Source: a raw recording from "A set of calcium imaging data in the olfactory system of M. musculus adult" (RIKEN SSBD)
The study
Two-photon GCaMP imaging in living adult mice, covering sensory neuron cell bodies, their axon terminals in glomeruli, and mitral/tufted cells. The collection compares activity during nasal airflow (natural breathing, artificial sniffing or continuous flow) and during odors at several dilutions.

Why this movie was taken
It is one trial of a series with benzaldehyde or valeraldehyde under periodic or continuous airflow. Here the label indicates benzaldehyde 1:100 with continuous airflow; the odor itself may be pulsed. The tissue is olfactory bulb, mitral/tufted cells (dendrites in glomeruli, inferred); GCaMP variant not recorded. Both panels show the same 509 x 24 µm strip, 0.66 µm per pixel, enlarged 3x. Top: fluorescence in gray, lightly smoothed. Bottom: dF/F against the mean of 47-52 s, 4 µm blur, detector offset not subtracted (black no change; red +30%, yellow +80%, white +150% or more; blue -25%, cyan -50%). 207 frames, each the mean of 3 scans, 0.106 s apart, cover 47.0-68.8 s of a 76 s recording. Stimulus times are not recorded; onset near 54 s is inferred from other sampled trials. Motion and bleaching are uncorrected, so shifts or drift can mimic signal changes. The trial was not chosen for its content and may be uneventful.

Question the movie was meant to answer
Does fluorescence along the strip change around the inferred odor time under continuous airflow, and if so where, when and in which direction?

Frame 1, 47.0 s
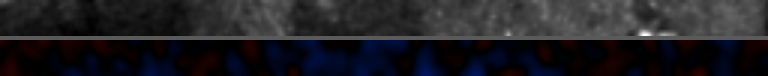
Mitral and tufted cells, the output neurons of the olfactory bulb, are probably being filmed where their apical dendrites branch inside glomeruli. Sensory neurons expressing the same odorant receptor send their axons into shared glomeruli and release glutamate onto these tufts, while periglomerular and short-axon cells shape the response locally and granule cells inhibit the lateral dendrites. GCaMP brightens as calcium rises with spiking and synaptic input, and dims if tonic activity is suppressed. In other work, sensory neurons also respond to the mechanical force of airflow, so sniffing alone can pace the bulb. Continuous flow should weaken that rhythm, letting the trial ask how benzaldehyde excites or inhibits the output cells without strong sniff-locked drive.

For now the tissue appears to be at rest, about 7 s before the inferred odor onset. Resting fluorescence varies along the half-millimetre strip, with brighter neuropil alternating with dimmer stretches. These may be glomeruli and the spaces between them, since a mouse glomerulus spans roughly 50-100 µm, and a few very bright spots could be strongly labelled somata or processes. Calcium shows only weak, scattered departures from baseline in both directions, with a slight deficit near mid-strip; single-frame noise could explain these, so no organised glomerular response is evident.

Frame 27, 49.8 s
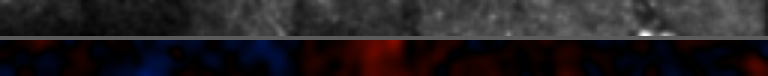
The output cells still appear to be in their pre-odor state, with calcium wandering around baseline rather than settling into a response. The dim middle stretch of neuropil ends the interval with the largest excursion so far: at 49.7-49.8 s its half nearest the brighter tissue rises by about 10-13%, reaching 20-25% only in small patches. That same stretch was slightly above baseline a second earlier and slightly below it half a second before this rise, so the mid-strip deficit noted at 47.0 s was a passing fluctuation, not sustained inhibition.

Some of these swings cover tens of micrometres and stop near borders in resting brightness, as would happen if dendrites within one glomerulus shared input and brightened together. Spontaneous mitral/tufted firing, or residual airflow-driven input from sensory neurons, could probably do this. Photon noise in dim tissue would look similar, and one brief rise cannot separate them. No repeating rhythm can be established, and the brightest spots stay in place.

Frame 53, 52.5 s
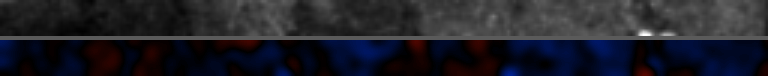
The output cells remain in their pre-odor state, and the mid-strip rise at 49.8 s was a brief transient. Activity then appears in neighbouring neuropil in turn: at 50.0-50.1 s the dim territory toward the far end rises by about 7-9%, more in patches, and at 50.2 s a narrow stripe follows one of the fine oblique processes, rising by about 8-14%. Each fades within 0.2-0.3 s. A signal that keeps the shape of a process is hard to explain by noise and suggests a brief burst in a dendrite or axon; the broader, dimmer rises could be separate glomeruli receiving independent input, though sampling noise remains possible there. A fall this quick would need a fast GCaMP. The processes stay in place, which makes tissue shift unlikely.

Afterwards only patchy fluctuation remains. By 52.5 s a shallow deficit of about 5% covers much of the brighter neuropil and part of the dim middle. Since much of that brighter neuropil was near or slightly above baseline at 51.1 s, steady bleaching alone does not explain it. Less tonic drive or a small focus change could. Before the inferred odor onset, it cannot be assigned to benzaldehyde inhibition.

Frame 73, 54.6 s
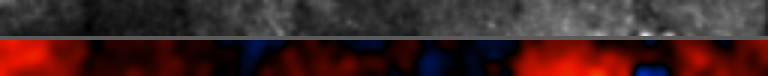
Groups of output-cell dendrites are now switching on together, probably the start of the odor response. Within about 0.1 s, from 54.5 to 54.6 s, calcium jumps by about 20% on average, and by more than 30% in places, in two distant territories: the dim neuropil at one end of the strip and a stretch beside the very bright spots. A weaker rise of about 10% lies beyond those spots and begins one step earlier, at 54.5 s. The oblique-process region and dim middle stay near baseline. Territories about 60-80 µm wide, with fairly sharp edges, fit separate glomeruli whose receptors bind benzaldehyde; glutamate from their sensory axons would excite the tufts, possibly amplified by external tufted cells. A pressure step at odor delivery could also contribute, most plausibly to the small early rise beyond the spots.

Only part of the long bright stretch responds, so resting brightness alone does not mark glomerular borders. The shallow deficit seen at 52.5 s reverses here, which argues against lasting suppression. The bright spots dim from 54.3 s at the strip's edge, more likely slight tissue movement than inhibition; the processes elsewhere stay put, so movement poorly explains the broad rises.

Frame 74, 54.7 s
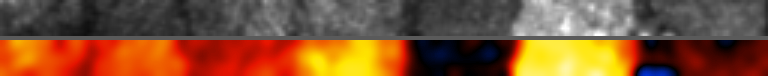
The output cells are now strongly recruited: within about 0.1 s, calcium rises across most of the strip. The early territory beside the very bright spots climbs from about 20-30% to 80-120% above baseline. The oblique-process region, near baseline a moment ago, joins at about 25-30%, and the neighbouring mid-strip neuropil jumps to about 70-80%. The other early territory, at the far end, doubles to about 45%, and the dim neuropil next to it switches on to about the same level; starting first does not mean responding most.

Between the two strongest territories, a stretch about 60-70 µm wide stays at baseline. This sharp gap suggests a glomerulus whose receptors bind benzaldehyde poorly, or one whose excitation is cancelled by lateral inhibition. It also argues against whole-field movement. Concentrated odor probably drives many glomeruli, with lower-affinity ones joining slightly later, while external tufted cells could sharpen the rise. A pressure step is a poor explanation for the territory beside the spots, because in valeraldehyde trials of the same field it barely changes; its drive is odor-selective. Beyond the bright spots the weak rise does not grow.

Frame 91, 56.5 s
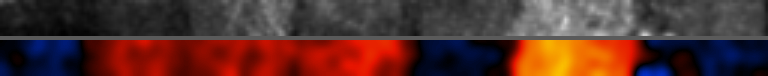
The output-cell dendrites are being driven in discrete bursts, each glomerulus-like territory with its own time course. Beside the very bright spots, calcium peaks near +135% at 54.8, 55.5 and 56.1 s and falls to about +45% between, so full bursts follow one another about 0.6 s apart without fading. The oblique-process territory and the dim neuropil near the far end pulse with them. Mid-strip behaves differently: it exceeds +150% from 54.8 to 55.2 s, then manages only about +70% at 55.7 s and +50% at 56.3 s, each time 0.1-0.2 s after its strongest neighbour. Receptor adaptation, transmitter depression or recruited local inhibition could shrink its response.

The far-end neuropil peaks first, at 54.7-54.8 s, and is back at baseline by 55.7 s, while its immediate neighbour stays active, so the two probably belong to different glomeruli. Pulsed odor delivery would explain shared bursts that begin with the response; respiratory drive is the alternative. The roughly 60-70 µm gap stays near baseline throughout, making a common movement or brightness artifact unlikely. Beyond the spots, a fine oblique process flashes at 54.9-55.3 s, perhaps a single neurite's burst. The late far-end deficit, about 5%, is too small to show inhibition.

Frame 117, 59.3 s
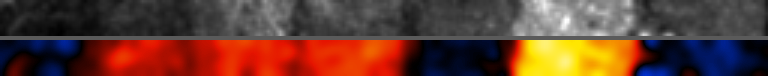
The output-cell dendrites stay excited by a regular train of bursts riding on a sustained response. Beside the very bright spots, calcium peaks at 56.7, 57.3, 57.9, 58.5 and 59.1 s, each near +120-130% and beyond +150% in the half nearest the gap, and falls to about +40-55% between. The 0.6 s period has been constant since onset, and no rhythm preceded it. That matches the artificial sniff cycle of other trials in this series, so the odor is probably pulsed into the continuous flow; residual breathing would also have to start at onset and keep that exact period. In other work, mitral and tufted cells follow odor pulses well above this rate (PMC9145232).

The oblique-process territory follows almost in step, peaking near +37-49%. Mid-strip peaks near +35-40%, but 0.1-0.3 s later, so it is low when its neighbours peak and high as they fall. Each glomerulus probably filters common input through its own receptor affinity, adaptation and local inhibition. Thin dark seams separate territories about 65-80 µm wide, supporting distinct glomeruli.

The unresponsive gap stays within about 5% of baseline, which argues against a global artifact. The far end swings weakly with the bursts, from baseline at peaks to about -9% between, so weak inhibition is possible there, but drift is too.

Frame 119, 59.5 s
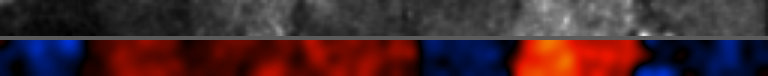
The output-cell dendrites enter another shared falling phase, as if the drive to all responsive glomeruli had just weakened. Within about 0.2 s, calcium in the territory beside the very bright spots drops from roughly +80-110% to +40-50%, and the oblique-process territory falls from about +35% to near +10%. Neither drops to its pre-odor level throughout, so some excitation or uncleared calcium remains. A roughly twofold fall this quick probably reflects a synchronous pause in firing, with calcium extrusion and a fast GCaMP setting the decay.

The mid-strip territory lags slightly: it is still near +30% at 59.4 s, when the oblique-process territory has already dropped, then declines too. Longer-lasting input or slower calcium clearance could explain this. The near-simultaneous decline favours common odor or airflow modulation over separate adaptation in each glomerulus.

The unresponsive gap dips to about -10%. Lateral inhibition might contribute, but a dip that small could equally be drift.

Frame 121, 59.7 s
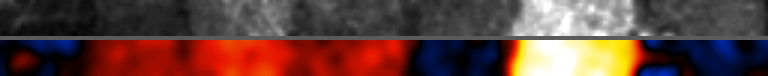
The output-cell dendrites are abruptly driven again, ending the pause seen at 59.5 s. In the territory beside the very bright spots, calcium more than doubles from about +35% to +70% in one 0.1 s step, then reaches about +125%, and beyond +150% in the half nearer the unresponsive gap. Its borders barely move as it brightens, as expected if dendrites confined to one glomerulus share excitation from sensory axons, probably boosted by external tufted cells. The uneven peak may reflect differently active tufts.

The oblique-process territory rises mainly a step later, staying near +10-15% at 59.6 s and reaching about +30% at 59.7 s; weaker input or stronger local inhibition could delay it. Mid-strip is still near its minimum at 59.6 s and only starting up at 59.7 s, at about +20%, as expected from its usual lag in each cycle.

This peak comes 0.6 s after the previous one at 59.1 s, on the same beat as every burst since onset, which fits regularly pulsed odor better than free breathing. The gap stays slightly below baseline, again arguing against a global artifact.

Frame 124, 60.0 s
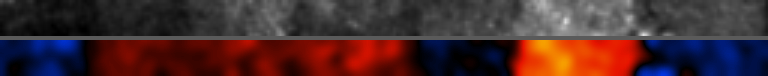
The output-cell dendrites fall back into another shared pause, so the drive that returned at 59.7 s was brief. Beside the very bright spots, calcium declines steadily from about +125%, beyond +150% in places, to about +40% by 60.0 s, roughly halving every 0.2 s. A smooth decay like this probably means firing drops sharply and calcium extrusion plus GCaMP kinetics set the rate. Its borders stay put while only the amplitude shrinks, as expected of a glomerulus losing common input.

The oblique-process territory, which rose a step late, also falls late: it holds near its peak at 59.8 s, then drops to about +10-15% by 60.0 s. The mid-strip territory reaches its own small peak only at 59.9 s and outlasts it at about +20%, again running late relative to the shared beat; later input or slower clearance could do this.

The burst lasted as long as its predecessors, with the same depth of fall, which fits an externally timed odor pulse. The far end sinks from about baseline to -7% as the others fall, so it too swings with the drive, too little to show inhibition.

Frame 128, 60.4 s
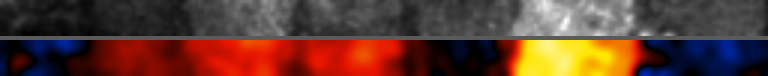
The output-cell dendrites receive another burst of drive, and it reaches the glomeruli in sequence. Calcium bottoms out at 60.1 s, then the territory beside the very bright spots leaps from about +35% to +90% in one 0.1 s step. It peaks near +115% at 60.3 s and is declining by 60.4 s. The oblique-process territory rises mainly one step later, to about +30%, while mid-strip reaches that level only at 60.4 s.

This order resembles the earlier cycles, so the delays probably reflect each glomerulus's input strength and local inhibition. In other work, glutamate input to output-cell dendrites differs in latency between glomeruli even for one odor (PMC8059884). Mid-strip keeps its late place in the cycle, still well below its onset peak.

Peaks at 59.1, 59.7 and 60.3 s are 0.6 s apart, and this is the tenth burst since onset, almost as large as the first beside the spots. Such regularity favours odor pulses into the continuous flow; intrinsic bursting or breathing would be expected to wander more. The gap stays near or slightly below baseline.

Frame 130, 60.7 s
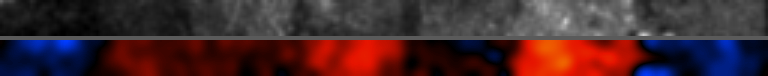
The output-cell dendrites enter the falling phase of the tenth burst, and their glomeruli differ in how well they hold their calcium. Beside the very bright spots, calcium falls from about +80% to +30% by 60.7 s, roughly halving in less than 0.2 s, as expected if firing drops and extrusion plus GCaMP kinetics set the decay. The oblique-process territory falls from about +30% to +7%, this time in step with it, so its late fall at 60.0 s was not a fixed property.

The mid-strip territory declines much less, from about +29% to +22%. It peaks later in every cycle, which makes later or longer-lasting input, or slower calcium clearance, more convincing than noise.

The far end darkens to about -8% on average, more in patches, close to its level in earlier pauses. It keeps swinging with the shared beat around a level now below baseline. Uniform bleaching fits poorly because the unresponsive gap stays near baseline, so reduced tonic activity is plausible, but this tissue is dim and drift remains possible.

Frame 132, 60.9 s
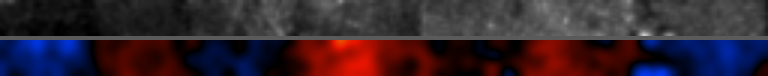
The output-cell dendrites sink deeper into this pause than in the earlier ones, and no new burst has arrived. Beside the very bright spots, calcium falls from about +30% to +18% within 0.1 s, then to roughly +10% by 60.9 s; earlier pauses ended there at +33-46%. The oblique-process territory loses its remaining excitation and dips slightly below baseline. With the last peak at 60.3 s, the next is due at 60.9 s on the steady 0.6 s beat and should already be rising steeply, so the drive has probably stopped, most simply because odor delivery has ended.

The mid-strip territory holds near +20%, and near +30% in places, becoming the most active part of the strip. Since its neighbours are nearly quiet, its own prolonged input or slow calcium clearance fits better than shared drive. The far end slips to about -11%, slightly below its earlier troughs; sustained suppression is possible but unproven.

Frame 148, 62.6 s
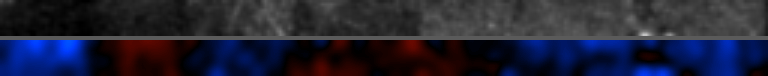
The output cells lose their phasic drive, and the odor response winds down in stages. Beside the very bright spots, calcium returns to about baseline by 61.2 s, then sits roughly 4-8% below it. No burst, even a small one, appears through 62.6 s, more than three cycles after the last peak. The train therefore ran for ten bursts over about 6 s and stopped, with no such rhythm before onset. Ongoing breathing would not switch on and off this way, so pulsed odor that has now ended is the likelier cause.

The mid-strip territory drops from about +20% to +10% by 61.2 s, holds near +10-15% for a second, and nears baseline only by 62.6 s. This plateau outlasts the fast decays seen earlier, so continuing weak input, perhaps from lingering odor or local external tufted cells, fits better than slow clearance alone.

The far end steps down to about -12% by 61.0 s and stays there. Bleaching fits poorly: in the other benzaldehyde trial of this field the same tissue also darkens, whereas after valeraldehyde under continuous flow it soon returns to near baseline. Odor-selective suppression is probable. In other work, suppressed mitral/tufted calcium usually accompanies reduced glutamate input (PMC8059884). Shallower deficits elsewhere, including the former responder, remain ambiguous.

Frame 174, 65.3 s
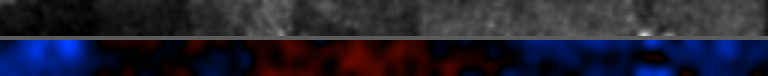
The output cells of one glomerulus become weakly active again, largely on their own. In the mid-strip territory, calcium climbs from near baseline at 62.6 s to about +16% at 63.4-63.5 s, dips, returns to about +16% at 63.9-64.0 s, and fades to near baseline by 64.9 s, with a weak return to about +7% at 65.2 s. The rise fills a stretch roughly 65 µm wide; the gap and the oblique-process territory rise by only about 5%, late in it.

The former responder beside the very bright spots stays slightly below baseline throughout, so this is not the shared drive seen earlier. These swings are larger and longer than the brief mid-strip flicker at 49.7 s, before odor, and similar ones follow benzaldehyde in the other trial of this field but not valeraldehyde under the same flow. A delayed after-effect, such as lingering odor acting on this glomerulus or slow excitation among its tufted cells, therefore fits better than spontaneous bursting.

The far-end deficit keeps nearly the same depth, about -14%. A level that stepped down as the bursts ended and then held suits sustained suppression better than bleaching, which should keep deepening, and the tissue shows no measurable sideways shift.

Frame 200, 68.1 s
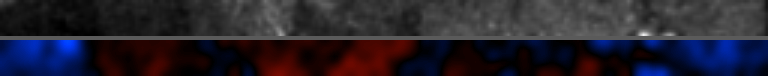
The output cells stay quiet compared with their odor response, but weak calcium elevation now spreads beyond one glomerulus. The mid-strip territory wavers between baseline and about +12%. At 66.5-66.9 s, the oblique-process territory and dimmer neuropil beyond it also reach about +7-11%, and even the usually unresponsive gap rises to about +6%. The extra rise recedes within about half a second, while mid-strip stays weakly elevated through 68.1 s.

So the late activity is not always confined to one glomerulus. Modest spontaneous or airflow-related drive shared by neighbours could explain this spread, perhaps coupled by short-axon or external tufted cells, but a small focus shift could too. No burst cycle returns.

The former responder remains about 4-5% below baseline until patches recover at 68.1 s. Recovery would favour fading post-odor inhibition over bleaching, but it appears at only one sampled moment. The far-end deficit holds at about -13% with a fixed pattern, strongest where resting fluorescence is brightest, as a proportional loss of tonic signal would be; sustained suppression remains the better reading there, though slow focus drift is not excluded.

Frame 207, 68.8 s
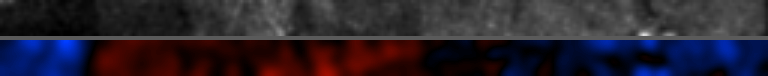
The output cells end the record quiet, with only weak, patchy calcium elevation. The mid-strip and oblique-process territories hover near +5-10%, while the dim neuropil toward the far end reaches about +8% at 68.3 s and then varies from frame to frame. These levels are far below the odor response and show no shared burst, so low spontaneous drive is possible, as is slow drift.

The former responder drops back slightly below baseline by 68.2 s, so the patches at 68.1 s were not a lasting recovery and do not favour fading inhibition. Beyond the bright spots the shallow deficit, about -7%, could be drift or bleaching. The far end still sits near -12%, barely shallower than four seconds earlier, which suits long-lasting suppression of a tonically active glomerulus better than progressive bleaching.

The territories remain separated by thin dark seams, several of them oblique or curved, as expected of neighbouring glomeruli with unlabelled juxtaglomerular tissue between them.

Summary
Mitral and tufted cells collect odor input through apical dendrites in glomeruli, where sensory axons release glutamate and local interneurons shape the output. GCaMP reports the resulting calcium. The imaged structures are probably these dendrites; dark, often oblique seams divide the strip into glomerulus-like territories.

Before 54 s, calcium only fluctuated, with brief local rises of about 7-13% near 49.7-50.2 s and no rhythm. Between 54.5 and 54.8 s most territories switched on: beside the very bright spots to about +135%, mid-strip beyond +150%, while the stretch between them stayed near baseline. Far-end excitation faded by 55.7 s.

The response was a train of ten bursts, 0.6 s apart, from 54.8 to 60.3 s. Beside the spots each burst reached about +115-135% and fell to +35-80% before the next, with little adaptation. Mid-strip shrank sharply after its first burst and then ran about 0.2 s behind. The train stopped after 60.3 s; the strongest responder reached baseline by 61.2 s, mid-strip by about 62.6 s, with a weak later return. The far end settled at about -13% to the end.

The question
Yes. Fluorescence clearly changes around the inferred odor time, mainly upward. The rise starts at 54.5-54.6 s, covers most of the strip by 54.7 s, and is strongest beside the bright spots and at mid-strip; the gap between them remains near baseline. Bursts then repeat every 0.6 s until 60.3 s, and 60.9 s shows their collapse.

Stimulus times are unrecorded and there is no odor-free trial here. Even so, in valeraldehyde trials of the same field the territory beside the spots barely responds, so a pressure step cannot explain its response. A pressure contribution remains possible for the small early rise beyond the spots, which both odors evoke. The lasting far-end decrease is probably suppression: it also follows benzaldehyde in the other trial, is absent late after valeraldehyde, and does not keep deepening as bleaching would. The shallower decrease beyond the spots is ambiguous.

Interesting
1. Ten bursts recur at a fixed 0.6 s despite continuous airflow, starting and stopping with the response. The other benzaldehyde trial and the valeraldehyde trials share this period, and periodic-airflow trials also show it before odor. Pulsed odor is therefore far likelier than breathing. Confidence is high in the rhythm, moderate to high in its cause. Recording odor concentration at the nose would settle it.

2. Mid-strip gives one very large burst, then much smaller ones lagging its strong neighbour by about 0.2 s, and outlasts it by over a second. Prolonged input or different local inhibition could do this. Confidence is high in the time course, low on mechanism. Imaging sensory terminals and output dendrites together in two colors would separate input from bulb processing.

3. The far end is briefly excited, then held below baseline by benzaldehyde, yet follows every pulse of valeraldehyde. Confidence is moderate in suppression. Glutamate imaging there, and local GABA-receptor block, would test reduced input against inhibition. The gap between the two strongest responders ignores both odors under continuous flow; a wider odor panel would find its ligand.

